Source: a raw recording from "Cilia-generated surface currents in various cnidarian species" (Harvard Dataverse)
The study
Live cnidarians of many groups (corals, anemones, corallimorpharians, zoanthids, octocorals, hydrozoans, scyphozoans, cubozoans and a staurozoan) were filmed with fluorescent beads to trace any water movement along the body surface, usually three specimens or colonies per species. No treatments or controls are recorded.

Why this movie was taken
It is one recording of that survey. A concentrated suspension of 63-75 µm beads was applied to a live sea anemone, a solitary polyp with tentacles around an oral disc; when is not recorded. Single-view magnified colour-camera video under red fluorescence lighting. Beads are bright dots, clumps or clouds, and discs when out of focus. Cilia are not labelled and no tissue stain is recorded. Orientation and scale are unknown; glow enlarges beads. The round black border is the edge of the optics. 300 frames, 0.1668 s apart, cover 12.0-61.9 s of a 151 s video, an excerpt chosen for a steady view; one frame in 5 kept, dark margins cropped, gamma 0.7. Beads can also move by sinking, leftover flow from application or the animal's own movements, and can stick in mucus; whole-view shifts and focus or brightness changes can come from the camera or operator.

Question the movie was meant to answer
Do beads move along this anemone's surface, and if so, where and in what direction?

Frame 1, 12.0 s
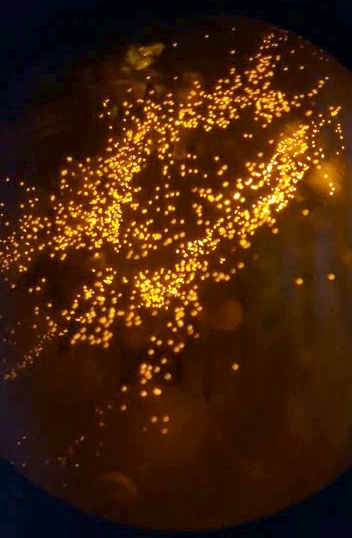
The animal is a sea anemone polyp: a muscular, two-layered body whose mouth opens in an oral disc ringed by tentacles. In other anemones, the epidermis carries cilia and secretes mucus. Beating cilia can carry particles across the disc, along the tentacles toward their tips or toward the mouth, serving cleaning or feeding, while ciliated grooves at the mouth can drive water into the gut. Muscles can also move particles by bending tentacles or reshaping the disc. Whether this species generates a surface current is what the beads will test; at 63-75 µm, they are far larger than a cilium's width and report bulk transport rather than individual beats.

At this moment the polyp carries a heavy but uneven bead load. Dense bands flank a sparser central area, with looser strings trailing beyond them, so the beads probably follow the relief of the disc or tentacles, collecting in folds or mucus. The unstained tissue is too dark to identify the mouth or assign each band to a structure. Settling during application could produce the same pattern, and some beads may still be suspended above the tissue. One frame cannot show transport; coherent bead paths relative to the tissue would be needed to support ciliary flow.

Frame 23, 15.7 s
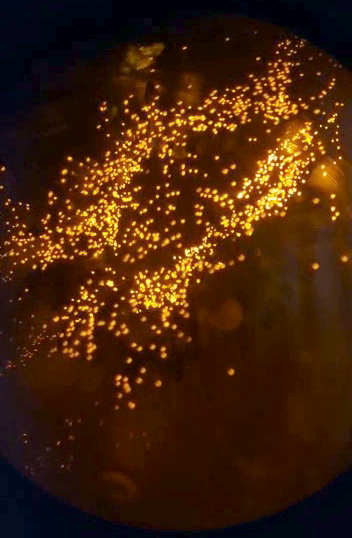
Beads over the polyp's outer regions are being carried away from its central bead field, while those in the centre hardly move. Below the dense bands, a loose cluster travels several bead widths outward at a fairly steady pace, keeping roughly the same spacing. The outer part of the near-side band streams off the polyp in much the same direction. Beads beyond the opposite flank drift away in a different direction, and most of the load along the upper edge slides toward that flank at a little over one bead width per second. One isolated bead between the lower streams barely shifts. Fixed background landmarks and these diverging paths rule out a simple camera shift or one uniform current.

The pattern fits ciliary transport from the disc toward the tentacles or margin, which would clear particles, but the anatomy is still unresolved. Leftover eddies from application, beads sliding down sloping tissue or slow tentacle bending could also contribute. The near-stationary central beads are probably resting on tissue or held in mucus where flow is weak. No beads visibly converge on a mouth.

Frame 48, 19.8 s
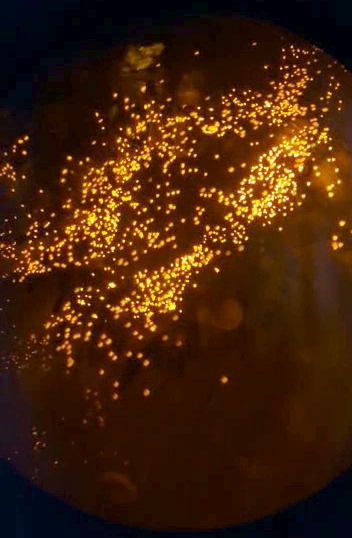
The polyp's surroundings continue to carry beads off the edges of the loaded area, while many beads in the sparse centre stay in place. Beads trailing from the lower flank move steadily outward, and the leading ones dim, probably as they sink or leave the focal plane. At the outermost edge of this stream, a few small, dim beads already run back toward the polyp, so outgoing water seems to turn round there. The isolated bead that barely shifted earlier now drifts slowly outward. On the opposite flank, beads leave along a different path, and the nearby dense band spreads into a looser patch, suggesting that parts of the load are mobile rather than firmly stuck in mucus. The outflow along the upper edge is slowing.

On the near side, across the polyp from that band, new beads come into view and move upward and partly inward at about two bead widths per second. Outward transport feeding a return eddy could explain both returning groups, and cilia may power it, but residual flow and sinking remain possible. Tentacle movement cannot be excluded, although the stable central beads argue against the whole disc contracting. No beads visibly enter a mouth.

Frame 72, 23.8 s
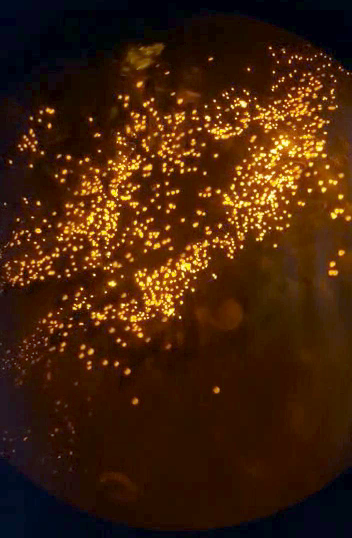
The water around the polyp now turns back on itself in two places, while the tissue beneath the central beads stays still. Along the upper edge, beads that were sliding toward the far flank slow, hook round and start back toward the near side; by the end of this interval more of them return than leave. Past the lower flank, a small bead followed outward since the start stops and reverses at the outer edge. The same beads going out and then coming back show a recirculation directly. Whether they change depth as they turn is not visible.

The near-side group continues upward and inward. Beyond the lower flank, the two isolated beads drift outward on nearly parallel paths at similar speeds, suggesting shared moving water rather than separate detachments, and a cluster beyond the far flank travels steadily past it. Both dense bands loosen unevenly, so much of this load is not bound in one mucus sheet, yet many central beads and a bright clump near the lower band hold, probably on tissue or in mucus. Cilia could drive the circulation, but a swing in leftover flow after application could also turn the upper stream. No beads visibly converge on a mouth.

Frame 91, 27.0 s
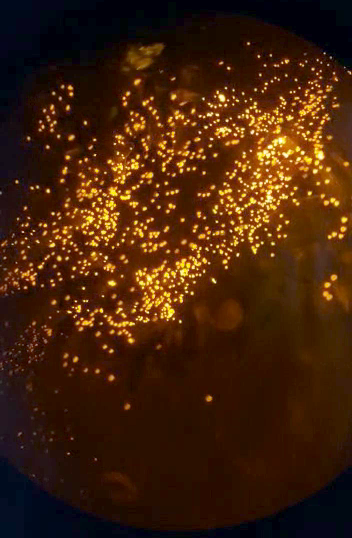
The load over the far flank's dense band is now being teased apart, some of it toward the polyp's centre. The band's inner edge creeps into the sparse gap while its brightest clump stays put, so loose beads are probably being sheared past others held by tissue or mucus. The neighbouring ring-like cluster also opens out. This qualifies the earlier picture of transport mainly off the edges: some beads at this flank move inward.

Around the polyp, paths differ by place. The two isolated beads keep drifting on side by side, beads beyond the dense flank descend along it, those near its upper end slide back across the top, and the group on the opposite side still rises and turns inward. Such opposed paths suggest recirculating water, possibly driven by cilia, though leftover eddies remain possible. Faintly ridged tissue becomes clearer beside the dense band, perhaps from a small tentacle or body-wall movement, or just scattered bead light. The centre remains still, and no mouthward stream appears.

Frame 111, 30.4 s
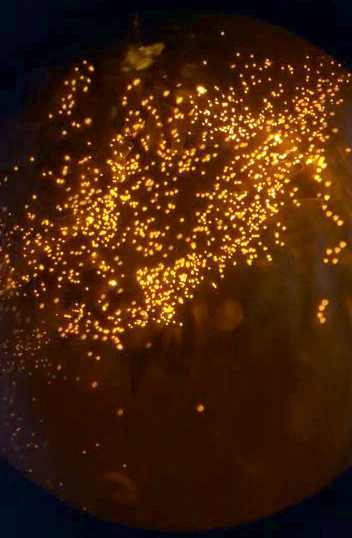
Beads in the water around the polyp still follow opposed paths, and past the lower flank two streams now cross. The two isolated beads and the trailing string continue outward, while a few small, dim beads farther out run back at an angle to them. At least one of these small beads had itself been carried outward earlier before turning at the edge, so they are outgoing beads on their way back, as in a recirculating cell. The return probably runs at another depth, because both streams share this side without mixing, but a single view cannot confirm it. Cilia could drive such a cell, and so could a leftover eddy.

Over the far flank, the ring-like cluster has dispersed and the bright clump beside it slides steadily across the top, within a return stream that now speeds up toward the near side. Loose chains beyond the band descend together. The band keeps thinning and spreading, so weakly held beads are still being sheared from its edges. A thin line emerging beside it may be a mucus thread or a tissue edge. The centre and inner lower band barely move, probably resting on tissue or held in mucus, and no beads visibly enter a mouth.

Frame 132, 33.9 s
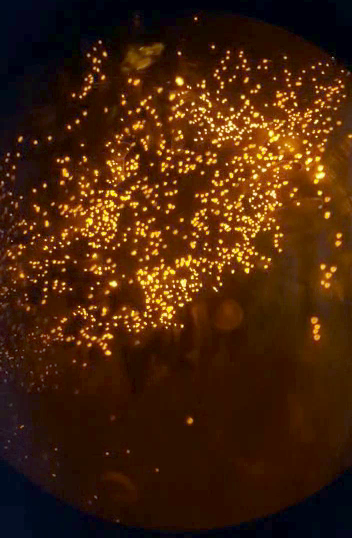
The water around the polyp keeps recirculating, and two of its streams now converge along the upper edge. Beads climbing the near side head inward along that edge, while the bright clump and smaller beads from the far flank slide across the top toward them at up to two bead widths per second. As they approach, both begin to bend outward, away from the polyp, so the meeting water probably leaves there as a shared outflow; some vertical turn is possible but cannot be seen. Cilia on the tissue could drive these streams, but a residual eddy remains possible.

Past the lower flank, the dim returning beads travel about twice as fast as the faster isolated bead and cross its course obliquely, which supports separate layers of outgoing and returning flow.

Over the far flank, the band thins further and its outer chains descend, while the thin line stays anchored as beads move past, so it is probably a tissue edge or attached mucus. Central beads still hold, and none visibly enters a mouth.

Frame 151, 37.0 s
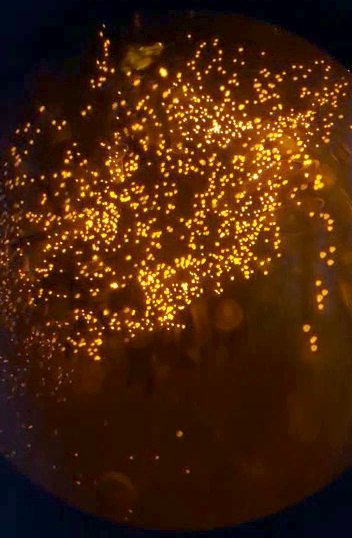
The water around the polyp keeps the same sense of circulation. Near-side beads rise and veer inward until, at the upper edge, a trailing string draws into a narrow line pointing away from the polyp, probably stretched where that stream meets the flow crossing the top and both turn outward. From the opposite side, the bright clump slides on steadily towards it. The far flank's bright bead group creeps in the same direction, while chains outside that flank descend and separate slightly, so speed differs even between neighbouring beads.

The small-bead return current past the lower flank still outruns the isolated bead, which moves obliquely the other way; its companion has almost faded, probably sinking or leaving focus. Two curved edges become clearer where beads have left the far flank. Their rounded, pale-rimmed shape is probably that of tentacle tips.

Central beads barely move, so this is mostly transport in overlying water. The top stream is near its fastest, about two bead widths per second. That makes continued driving, possibly by cilia, plausible, but three seconds cannot exclude a slow eddy.

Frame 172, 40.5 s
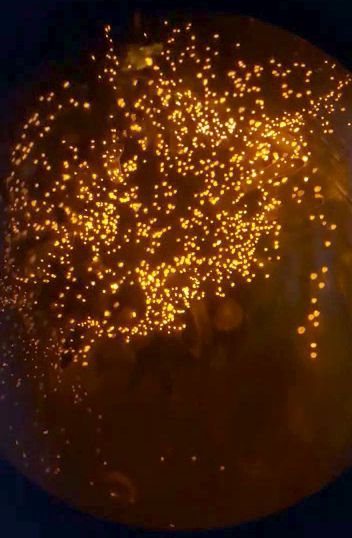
The water over the polyp's far flank keeps pulling its bead load apart, while the outward stream beyond it appears to lose speed. The flank's bright group opens into separate beads, and a sparse gap now divides the upper load from the lower band, whose beads shift little. The band is therefore being sheared between moving water and a more securely held layer, probably on tissue or in mucus. Outside the flank, the rear beads of the descending chain travel roughly three times as far as its two foremost beads, so the chain bunches up. The flow probably weakens or turns up or down there, as at the edge of a recirculating cell.

Near-side beads still climb and streams still cross the top toward them. Where they meet, the upright string moves on outward at less than half the pace of the beads climbing toward it, so water is leaving the polyp there, but slowly. The last isolated bead fades from view, while three small returning beads continue steadily past. Persistent circulation remains compatible with ciliary driving or residual flow.

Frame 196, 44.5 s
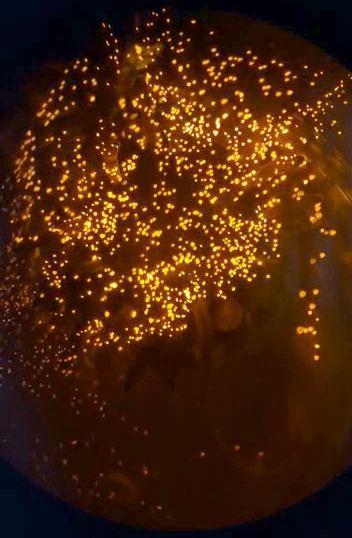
The water over the polyp is still circulating, while the stream descending beyond its far flank has almost stalled at its leading end. The foremost beads there barely advance, yet those behind keep arriving and the column shortens. This supports a weak-flow zone where water may turn up or down, although a single view cannot show it.

The upper far-flank load keeps sliding toward the polyp's near side, leaving a hooked line exposed and anchored as beads pass. With a smooth edge running back from it toward the disc, it is probably the outline of a tentacle and its tip. Near-side beads keep rising and turning inward. Past the lower flank, the three small beads travel steadily and bend slightly toward the polyp, while more dim beads spread along behind them. On this lower near side, more beads now return than leave, so the return current is broad.

The central beads and lower band still hold. Over one smooth, finger-like structure at the near side, a few small beads shift toward its outer end while brighter ones nearer the disc stay put. They are too few to separate surface transport from drag by passing water.

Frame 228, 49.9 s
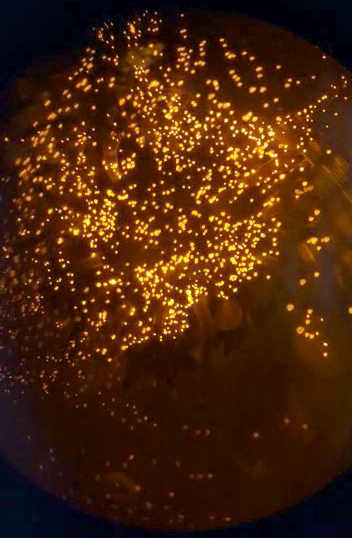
The water beyond the polyp's far flank now behaves as expected where a stream dies out. The leading beads of the descending column stop and creep sideways, while followers catch up, so the column shortens and widens. This strengthens the weak-flow reading, though any vertical turn stays unseen.

At the upper edge, near-side beads and those crossing the top collect into a denser cluster. The stream across the top is clearly slower than in the previous interval. The upper load keeps sliding toward the near side, while beads below it hold. Among the held beads, a smooth, finger-like structure, probably a tentacle, stays in place to within about a bead width. Bright beads hold near its disc end, but several small beads creep along it toward its outer end at about a quarter of a bead width per second, and others slip off its side. This is slow, tipward movement of the kind tentacle cilia could produce, although water drifting outward above it could also drag these beads.

Past the lower flank, the three small beads continue at a similar pace, with more following the same course. Flow this persistent suits ciliary driving, but a slow residual eddy is still possible.

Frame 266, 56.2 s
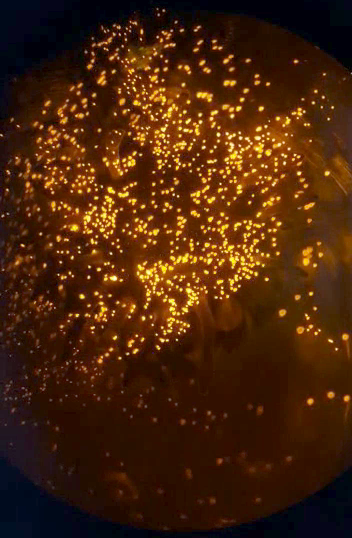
The polyp's probable near-side tentacle now shows both slow movement and slow bead transport. It shifts by about half a bead width and its outer end bends slightly, carrying its attached beads with it. Small beads that had crept along it gather at its outer end and another follows from below, while the bright beads near the disc stay attached. Cilia carrying particles tipward would fit, but so would drag from water moving outward above.

The small-bead current past the lower flank is nearing the stalled stream beyond the far flank. Three beads cross toward that side and bend up toward the polyp; the leaders slow while the follower gains on them, and all brighten, possibly by moving into focus or stronger light. The descending column's lowest beads meanwhile creep sideways in diverging directions. Water may turn vertically or spread out where the two streams approach.

The upper-edge stream has lost over a third of its peak speed, in the same place and not only where streams meet, so this part of the circulation is fading. On the lower flank, loose beads begin to creep outward in a narrow file past held neighbours.

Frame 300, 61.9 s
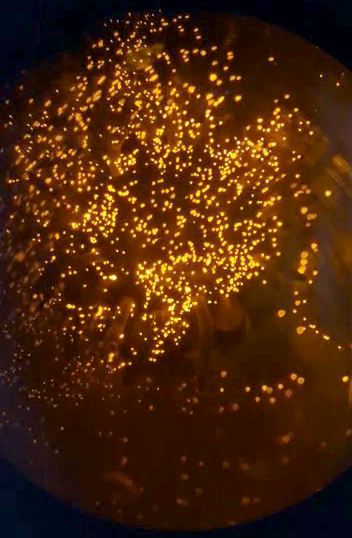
Beads creep outward across the polyp's lower flank in a narrow file, at roughly half a bead width per second, passing held neighbours on both sides. The file leaves the outer corner of the lower band and runs past or over a bulge that is probably a tentacle. It is a candidate for transport along the surface, though a slow lane of water between tentacles could look the same. On the near-side tentacle, beads remain collected at the outer end. Another finger-like shape sharpens at the lower flank as beads thin, probably a tentacle uncovered or moved into focus.

The small-bead current past the lower flank keeps flowing at an almost steady pace. A train of about seven beads crosses toward the far side, curving up and brightening as it rises or comes into focus, and it skirts the stalled column, whose lowest beads barely move. The stream across the top has fallen to half its peak speed or less.

Over this excerpt, water circulates around and above the polyp while most of the surface load stays still. One arm fades and another persists, so residual flow, ciliary driving or both remain possible without an unloaded control. No beads visibly enter a mouth.

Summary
A sea anemone can move particles with beating epidermal cilia, hold them in mucus, or shift them by muscle. At 12.0 s this polyp carried dense bead bands around a sparser centre. Until about 20 s, beads left the edges of the load while central beads barely moved. Then flow turned back: the upper-edge stream reversed at about 22 s, and beads carried out past the lower flank turned at the outer edge and came back as a current of small beads. By 27.0–37.0 s, near-side beads rose to meet beads crossing the top, both bending outward where they met, while chains descended beyond the far flank and stalled by 49.9 s. The upper stream then faded to about half its peak speed, whereas the small-bead current held its pace to 61.9 s. Probable tentacles emerged. One shifted by about a bead width while a few beads crept to its outer end. Muscle is unlikely to explain most of the motion. The circulation's driver remains unidentified.

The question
The movie answers this partly. Most bead movement is in water around and above the anemone: outward from the lower flank and toward the far side along the upper edge (12.0–20 s), back across the top and upward on the near side (from about 22 s), downward beyond the far flank (to 44.5 s), and returning past the lower flank (clear from 27.0 s). There is no single direction. Near the surface, central and inner lower-band beads hold throughout. Slow outward movement appears in two places: a few beads creep along one probable tentacle toward its outer end (40–62 s, about a quarter of a bead width per second), and a narrow file crosses the lower flank (50–62 s, about half a bead width per second). None visibly enters a mouth. Without depth, visible cilia or an animal-free control, these frames cannot separate ciliary pumping from residual or other flow.

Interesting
1. The same beads go out, turn and come back. One bead followed from 12.0 s turned at about 20 s and then crossed some 70 apparent bead widths, probably about 5 mm. Near-wall vortices made by cilia on a coral under flow were only 0.2–0.5 mm across [PMC7200650], so a cell this large may owe more to application, sinking or lamp-driven convection. The loop is clear, its cause uncertain. Film an empty dish and a dead polyp under the same light, then reversibly arrest the cilia.

2. The upper stream loses about half its speed from its 34–40 s peak to the end, while the small-bead current stays near two and a half bead widths per second. Leftover flow may be decaying in one place while something else sustains another. Confidence is low, since beads may also change depth. Repeat with a light sheet and follow the flow for several minutes before and after adding beads.

3. Beads creep tipward on one probable tentacle while others beside them hold (40–62 s). Weak cilia could do this: in the anemone Nematostella, tentacle cilia are sparse, beat irregularly near 1.3 Hz and carry hardly any mucus [PMC12626907]. Passing water could drag the beads too. The creep is fairly certain, its cause is not. Use smaller tracers and side views, and image the cilia at high speed.

